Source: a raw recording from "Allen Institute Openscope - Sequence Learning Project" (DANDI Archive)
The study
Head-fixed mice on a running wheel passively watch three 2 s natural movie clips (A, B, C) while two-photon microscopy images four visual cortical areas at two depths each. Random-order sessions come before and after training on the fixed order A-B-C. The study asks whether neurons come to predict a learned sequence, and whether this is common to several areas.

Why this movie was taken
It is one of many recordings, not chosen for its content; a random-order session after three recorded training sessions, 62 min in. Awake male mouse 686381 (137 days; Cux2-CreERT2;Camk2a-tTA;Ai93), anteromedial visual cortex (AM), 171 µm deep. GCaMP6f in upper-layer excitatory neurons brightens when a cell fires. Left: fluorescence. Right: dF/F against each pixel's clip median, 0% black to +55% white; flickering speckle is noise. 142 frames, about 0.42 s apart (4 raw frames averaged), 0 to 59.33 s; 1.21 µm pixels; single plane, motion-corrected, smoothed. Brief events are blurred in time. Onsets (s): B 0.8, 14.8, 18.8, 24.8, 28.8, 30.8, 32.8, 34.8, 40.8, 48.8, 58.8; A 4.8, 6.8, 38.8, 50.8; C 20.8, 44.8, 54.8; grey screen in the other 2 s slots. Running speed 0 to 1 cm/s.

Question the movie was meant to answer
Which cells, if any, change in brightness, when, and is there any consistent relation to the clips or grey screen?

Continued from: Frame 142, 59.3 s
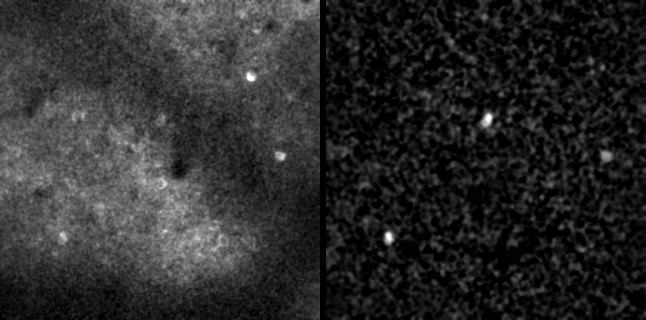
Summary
Layer 2/3 pyramidal neurons in AM fire sparsely, and each burst lets in calcium that brightens GCaMP6f for longer than the spikes last. Only a few cells were active at once, but the clips engaged different cells in repeatable orders. In B, the structure beside the dark band lit at about 0.2 to 1 s (15.6, 19.4, 29.5, 41.2, 59.3 s), the lower-left neuron usually peaked at 1 to 1.7 s (16.0, 34.1 s), and the left-edge neuron came last in all ten complete presentations (20.6, 36.6, 42.5 s). In A, a small lower-centre structure lit at 0.2 to 0.5 s, the lower-right neuron at 0.5 to 0.8 s, the centre-left neuron at 1.1 to 1.4 s, and a small structure across the dark band as the clip ended; all four fired in all four A's (7.6, 40.0, 52.2, 52.6 s). C had weaker followers, mainly two cells at the upper edge of the dark band about 1.2 s in (56.0 s). Most signals cleared in grey, although spontaneous firing continued.

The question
Answered for this minute. The early structure was clear in ten of eleven B's and weak in the eighth. The lower-left neuron fired in all eleven, from one soma; its neighbour fired once only. The left-edge neuron marked late B in all ten complete presentations, sometimes weakly. None of the three responded to A or C, though the lower-left neuron fired in grey at 3.8 s. The A set did not respond to B; the centre-left cell was faintly lit once as C ended. B cells followed B after grey, B or A. No cell was consistently tied to grey. The right-hand neuron is mixed. The field-wide speckle follows the clips too, but it changes equally in dark and bright tissue, and the same clip-by-clip profile appears in this mouse's PM recording and not in another mouse's AM recording. It is probably screen light, not neuropil; the patchy rise at 8.8 to 9.3 s is the exception. Three C's and one minute leave C and learned prediction unresolved.

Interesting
First, neurons take turns within A as well as B. Each may follow a different moment or feature of its clip, as visual neurons do for longer movies (PMC10619982). I am confident of the order, less so of the cause. In a recording of this field 18 days earlier, late in the first training session on record, cells at matching places already preferred early A, mid B and late B, so these preferences did not need the later sessions. Playing clips reversed or scrambled, and imaging before any exposure, would separate content, elapsed time and learning.

Second, the right-hand neuron fires late in or just after all ten complete B's and around the end of all three C's (23.1, 46.7, 56.8 s), yet also in grey (14.7 s), in A, and soon after the last B began. It might signal clip endings, share a visual feature across clips, or be partly spontaneous. Confidence is low. Varying clip length and adding many trials while tracking the pupil would help.

Third, one cell across the dark band stays bright throughout, with only a modest rise at 25.2 s, and a bright cell sits at the same place 18 days earlier. It may hold high resting calcium, express much indicator, or be unhealthy. Its persistence is clear, its cause is not. Imaging at the indicator's calcium-independent wavelength, depth stacks and later histology could distinguish these.

